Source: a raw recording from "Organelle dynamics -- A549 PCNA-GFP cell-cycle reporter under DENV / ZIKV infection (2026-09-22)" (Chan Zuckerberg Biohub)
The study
Live A549 human lung adenocarcinoma cells, endogenously tagged with PCNA-GFP, were left uninfected or infected with dengue or Zika virus at MOI 5 (70,000 cells seeded per well) and imaged in 3D on the mantis label-free and light-sheet microscope.

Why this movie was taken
It is one of 28 fields from the dengue well of a collection following a cell-cycle reporter with and without infection; it was not chosen for what it shows and may be uneventful. Left: PCNA fluorescence (white), a reporter of S-phase DNA replication foci. Right: label-free phase of the same field, one plane. No channel reports which cells are infected. 91 frames, 30 min apart, from 3 to 48 h after infection, so virus addition is not filmed; 0.227 µm per pixel. The fluorescence is a projection that may not span the cells' whole depth, reduced in size, at fixed contrast with gamma 0.55; the brightest parts can saturate. Bleaching, drift and focus are uncorrected. Fields of one well may overlap, so they are not independent replicates.

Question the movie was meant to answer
How, if at all, do the PCNA signal, cell-cycle behaviour and appearance of cells in a dengue-exposed culture change between 3 and 48 h after infection?

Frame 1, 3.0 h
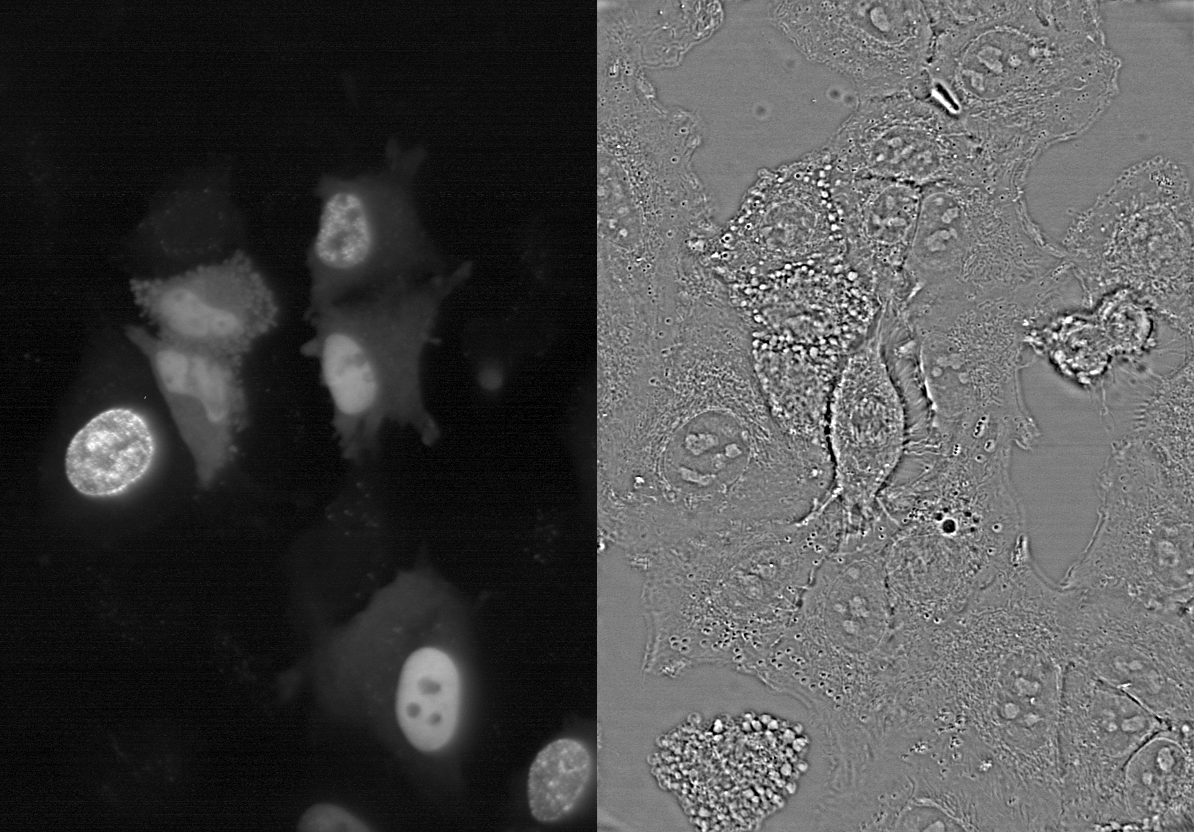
These A549 cells, epithelial in origin, carry PCNA-GFP made from its own gene. PCNA is the sliding clamp that holds DNA polymerase on the template. It is normally spread through the nucleus in G1 and G2, gathers into foci where DNA is copied in S phase, and disperses through the cell at mitosis. Dengue virus replicates its RNA on remodelled ER membranes in the cytoplasm, so any effect on the cycle would probably be indirect, through stress, interferon signalling or viral proteins.

At 3 h the culture is unsynchronised. Three nuclei are in S phase: the large one at the left has foci along its rim and in interior clusters, suggesting mid to late S, and two others are also speckled. The smooth nucleus in the lower cell excludes PCNA from its nucleoli, so it is in G1 or G2, which one frame cannot separate. Many nuclei visible in phase have little PCNA signal, so reporter level varies between cells and only a subset can be staged.

Most cells are spread flat with clear nucleoli, but a PCNA-negative one near the centre has pulled back on retraction fibres, perhaps for mitosis. Two vesicle-packed neighbours hold much PCNA in the cytoplasm, which stress or a recent division could explain. A PCNA-negative mass at the lower edge is covered in blisters and may be unhealthy; similar blistered cells sit in uninfected fields at this age, so it is not a sign of dengue.

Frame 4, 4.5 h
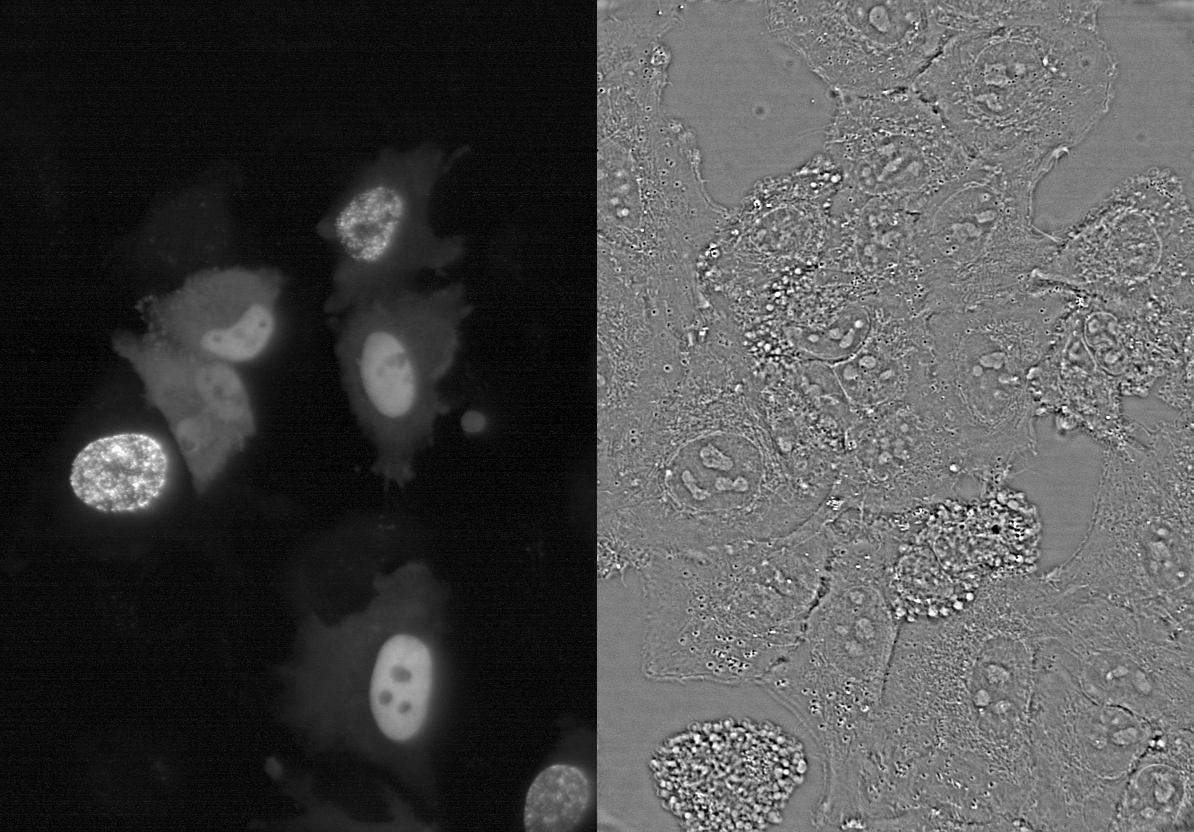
The culture is still cycling: a weakly PCNA-positive cell retracts and rounds by 3.5 h, forms two rounded bodies by 4.0 h, and its products are re-spreading, covered in blebs, at 4.5 h. This fits mitosis and cytokinesis, though chromosomes are not resolved; the faint PCNA spread through both bodies fits it too. The cell that stood on retraction fibres at 3.0 h has flattened by 3.5 h, and a rounded pair at the right edge also flattens, exposing nuclei with nucleoli, so that pair had probably just divided.

Because these re-spreading cells are vesicular and blebbed, the PCNA-rich vesicular neighbours may be recent daughters rather than stressed cells. The upper one supports this, as its PCNA concentrates in a smooth nucleus with clear nucleoli, as expected on entry into G1. The lower one stays diffuse and its nuclear outlines overlap, so it is unclear. The blistered mass at the lower edge is unchanged.

The large S-phase nucleus redistributes its foci into denser, sharper clusters as new replication domains fire, while the smooth nuclei show no foci and so remain in G1 or G2. Nothing here points to dengue-induced arrest.

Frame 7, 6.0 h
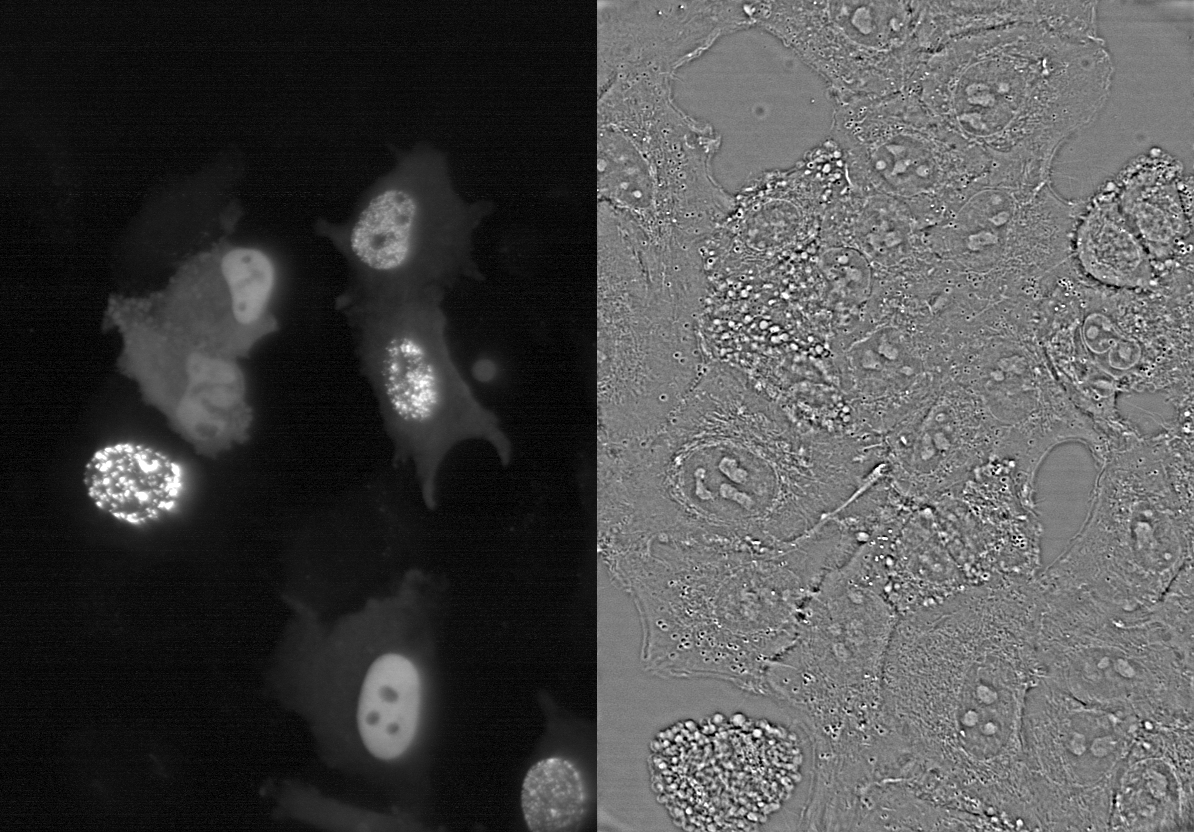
The smooth nucleus in the central cell appears to enter S phase, and the switch is abrupt. Its PCNA is even at 5.5 h, but by 6.0 h bright foci fill the nucleus and the nucleoplasm between them is dimmer, as expected if the clamp is loaded from the soluble pool onto newly fired origins. That would put this nucleus in G1 beforehand. Repair of widespread DNA damage could also make foci, so their evolution over the next hours is the test.

The large S-phase nucleus gathers PCNA into fewer, larger clusters, consistent with moving into later-replicating chromatin. The lower smooth nucleus stays unstaged.

A PCNA-negative cell at the right retracts by 5.0 h, rounds by 5.5 h and is two apposed bodies by 6.0 h, so division continues; the earlier blebbed daughters keep flattening. The lower PCNA-rich cell shows two adjoining nuclear profiles, so it may be binucleate. Dengue has not visibly blocked S entry or division here, though these cells' infection status is unknown.

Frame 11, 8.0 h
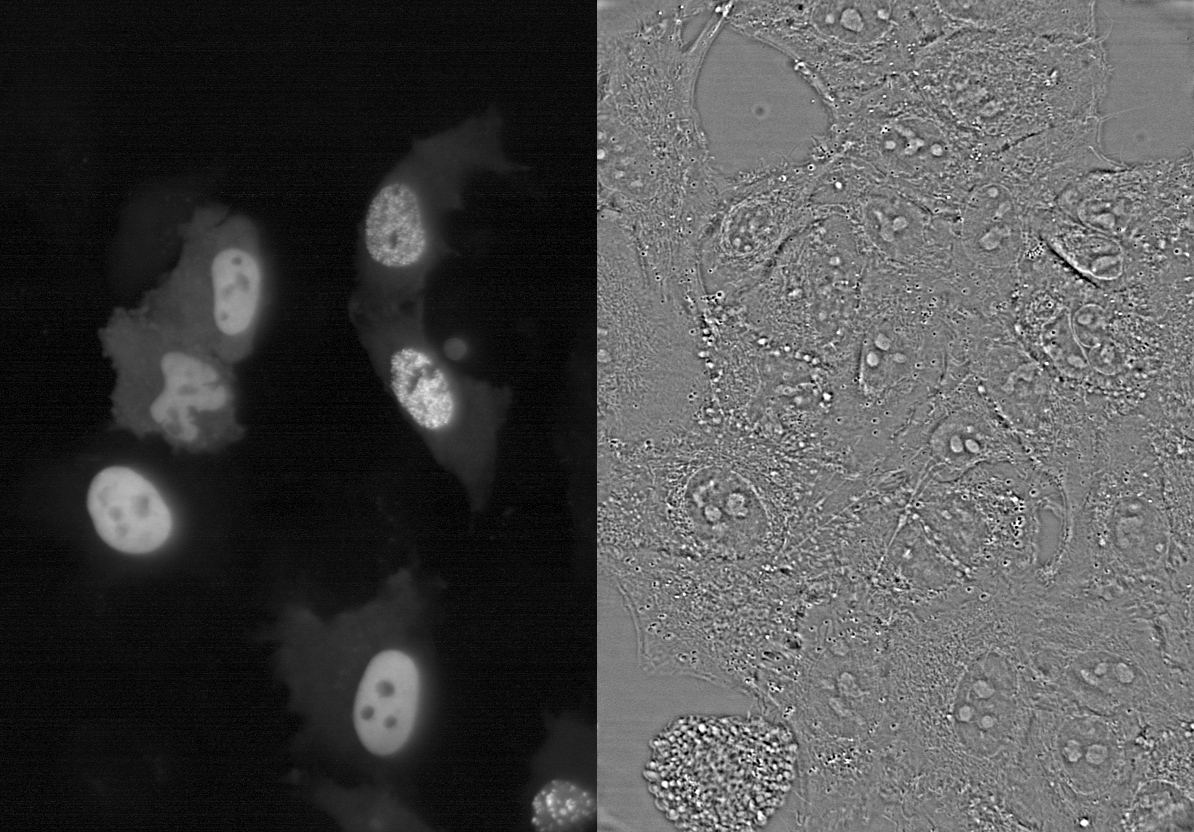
The large nucleus completes DNA replication and enters G2. Its PCNA is packed into large clusters at 6.0 h, leaves only scattered rim and interior foci at 6.5 h and traces at 7.0 h, and is even outside the nucleoli by 8.0 h. The clamps are probably unloaded, a job known to depend on ATAD5, once the last late-replicating chromatin is copied; the return of a bright, even nucleoplasm argues against protein loss.

The central nucleus keeps its foci, which become finer and more numerous, favouring early S phase over damage repair, though not excluding it. The nucleus above stays finely speckled, and the one at the lower right coarsens, as in later S.

The two PCNA-rich neighbours lose their surface vesicles, flatten and raise nuclear over cytoplasmic PCNA, supporting recent daughters entering G1. I called the lower one possibly binucleate; it now looks like a single, deeply lobed nucleus. The newly divided pair at the right also re-spreads, revealing nucleoli. Dengue exposure has not prevented S-phase completion here.

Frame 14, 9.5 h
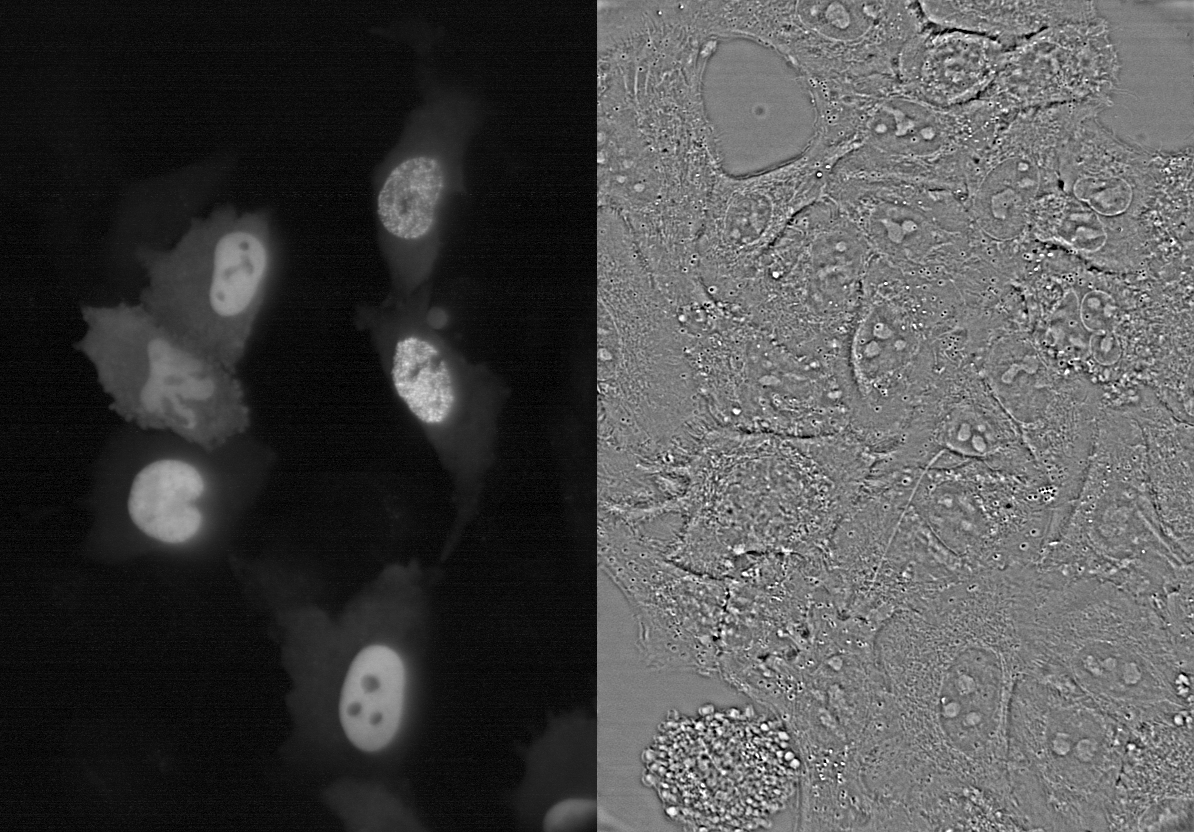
The large left nucleus is leaving G2 and entering mitosis, about 2 h after its replication foci disappeared. It rounds from 8.5 h, and by 9.5 h its nucleoli have faded, a deep notch indents one side and its outline is lost in phase, all fitting prophase. Faint PCNA now fills the surrounding cytoplasm while most stays nuclear, so the envelope is probably just becoming leaky. In other cells, microtubules and dynein at a centrosome dent the envelope before breakdown, which could explain the notch.

Two weakly PCNA-positive cells also divide: one at the top rounds on retraction fibres at 8.5 h and leaves a flattening pair by 9.0 h; one below the left nucleus goes from flat to two apposed bodies between 8.0 and 8.5 h.

The lower-right nucleus loses its coarse foci by 8.5 h, suggesting S-phase exit, though it is partly out of view. Both central nuclei keep replicating. The lobed nucleus dims toward its cytoplasm, weakening my reading of steady G1 nuclear accumulation.

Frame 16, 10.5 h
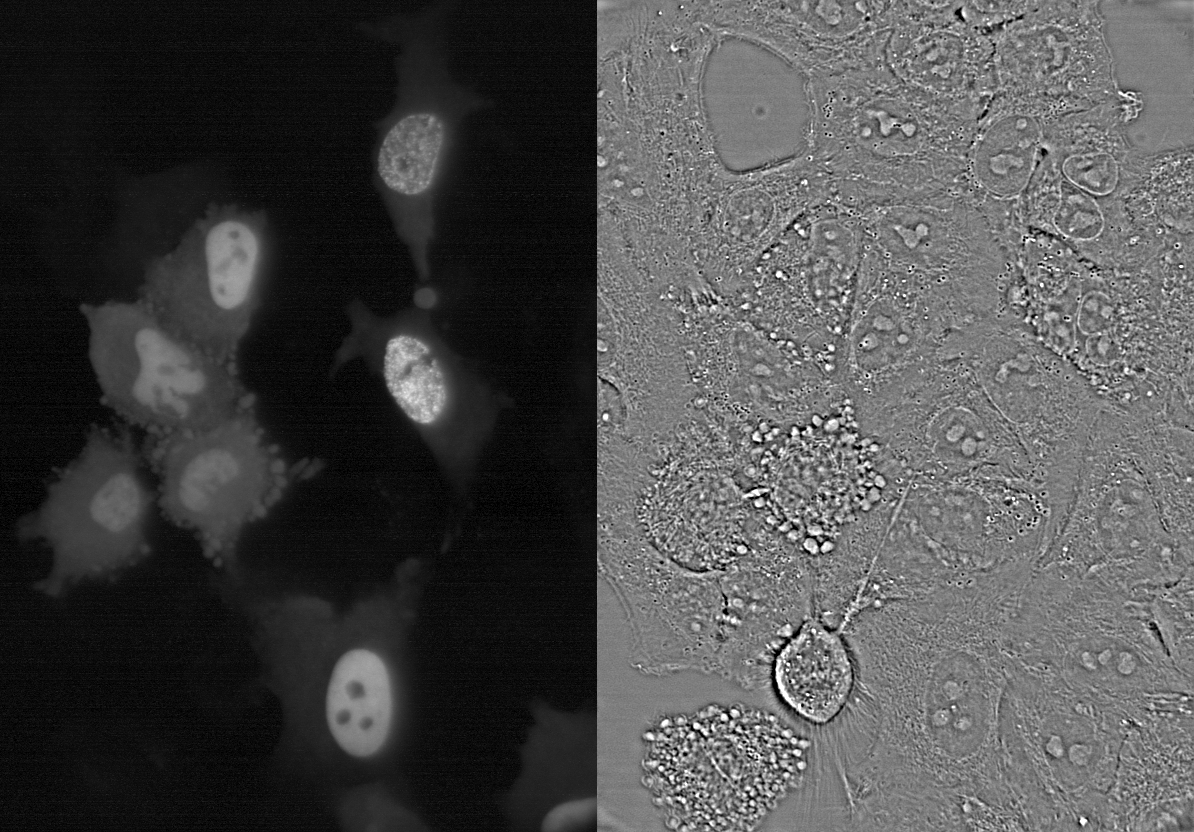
The large left cell completes mitosis, confirming the prophase reading. By 10.0 h its nuclear envelope has broken down, releasing PCNA through the cell, and a furrow is pinching it into two lobes. The faint darker band in each lobe is probably a separated chromosome set excluding soluble PCNA, as in late anaphase or telophase. By 10.5 h each daughter has a discrete, PCNA-enriched nucleus, so the envelopes have probably resealed and nuclear import has resumed, though much PCNA is still cytoplasmic. The daughters re-spread while blebbing, the right one more strongly, which supports reading the earlier vesicular neighbours as post-mitotic.

This cell has now gone from replication through G2 to division without visible arrest; loss of foci to furrowing took about 2.5–3 h. Its infection status remains unknown.

A PCNA-negative cell beside the blistered cell rounds on retraction fibres by 10.5 h, probably entering mitosis. The central nucleus still replicates 4.5 h after its foci appeared, further favouring S phase over repair.

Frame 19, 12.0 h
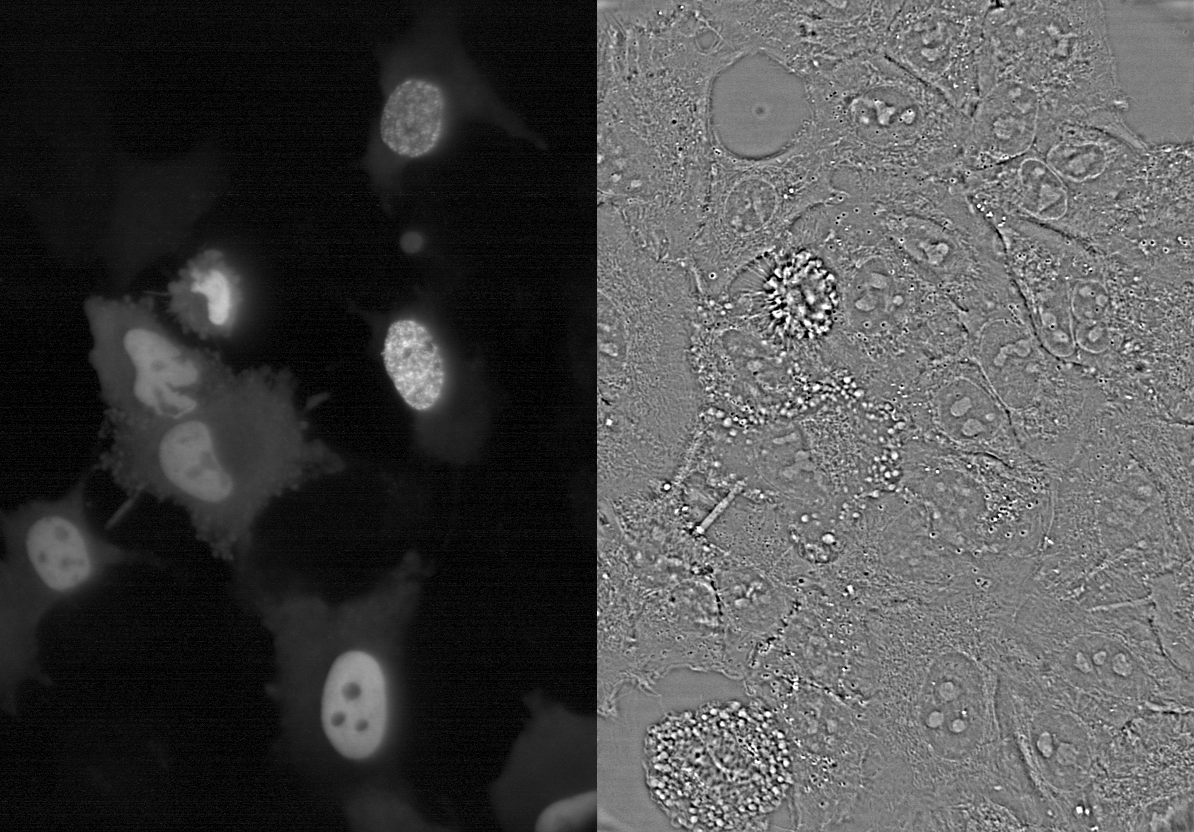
The upper of the two PCNA-rich neighbours collapses abruptly, probably by apoptosis. At 11.5 h it is still spread, with an even nucleus and clear nucleoli; by 12.0 h it has shrunk into a small body covered in blebs, its nucleus compacted into a bright crescent. PCNA stays concentrated in that nucleus instead of spreading through the cell, which argues against mitosis. The higher signal probably reflects compaction, not synthesis. My earlier reading of this cell as a healthy daughter in G1 therefore needs qualifying: it may have been damaged. Dengue, a faulty division or imaging stress could each be responsible, and its lobed neighbour remains intact.

Elsewhere the cycle continues. The new daughters' nuclei enlarge and regain nucleoli and nuclear PCNA as import proceeds, entering G1, though the right one still blebs. The rounded PCNA-negative cell has become two flattening bodies by 11.0 h, consistent with division. Both central nuclei still replicate, while the lower smooth nucleus has shown no foci for 9 h.

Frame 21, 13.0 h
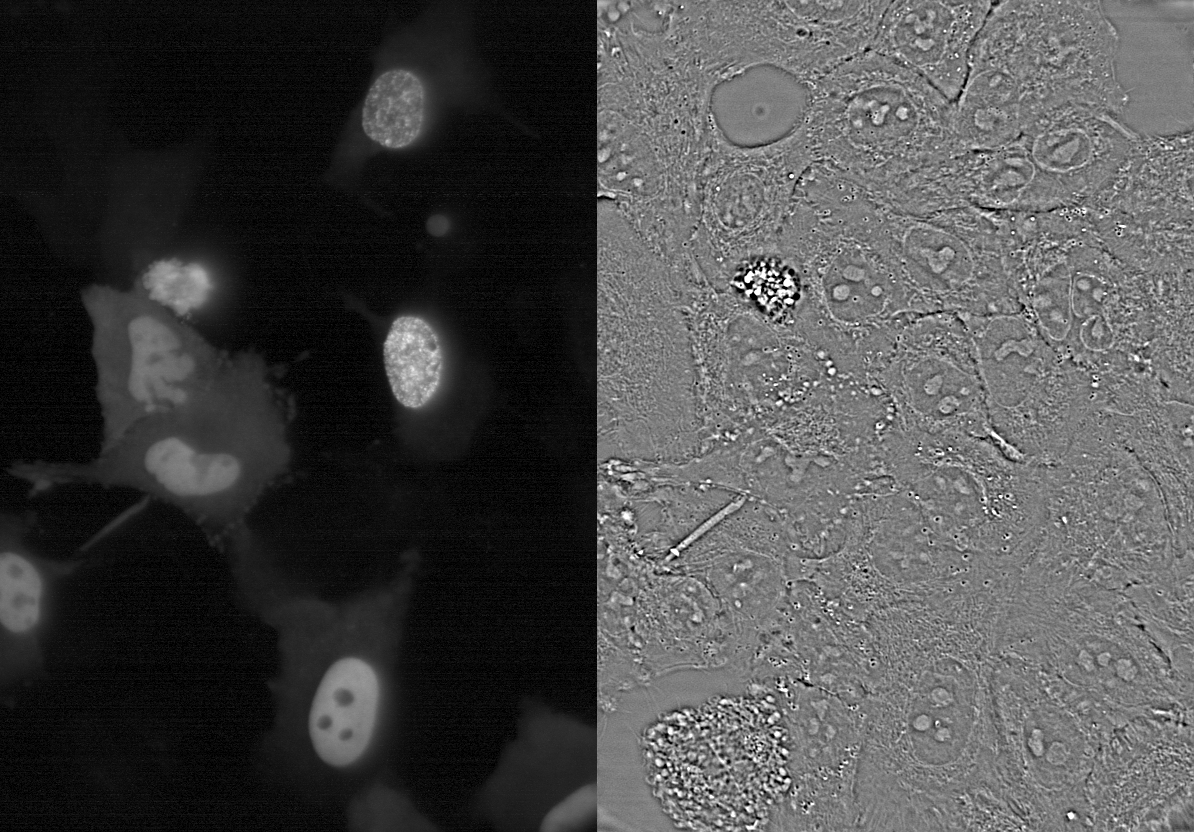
The collapsed cell has not recovered, and its death has reached the point where nuclear compartmentalisation appears to fail. The bright nuclear crescent at 12.0 h gives way by 12.5 h to PCNA spread through a small, blebbed body, which stays compact and granular at 13.0 h. Permeabilisation of the nuclear envelope or fragmentation of the nucleus would explain this. PCNA also spreads at mitosis, but the prior nuclear compaction, shrinkage and lack of a furrow favour apoptosis, cause unknown.

The recent sister cells move apart, and the thin, straight PCNA-containing strand between them lengthens. It is probably a cytoplasmic bridge awaiting abscission, though a retraction fibre is possible. The right sister blebs less and extends a process, so it is completing post-mitotic spreading; its nucleus bends into a kidney shape without foci, as expected in early G1.

Both central nuclei still replicate, the lower now 7 h after its foci appeared, while the upper one's foci look patchier, perhaps mid-S. Its lower smooth neighbour remains focus-free.

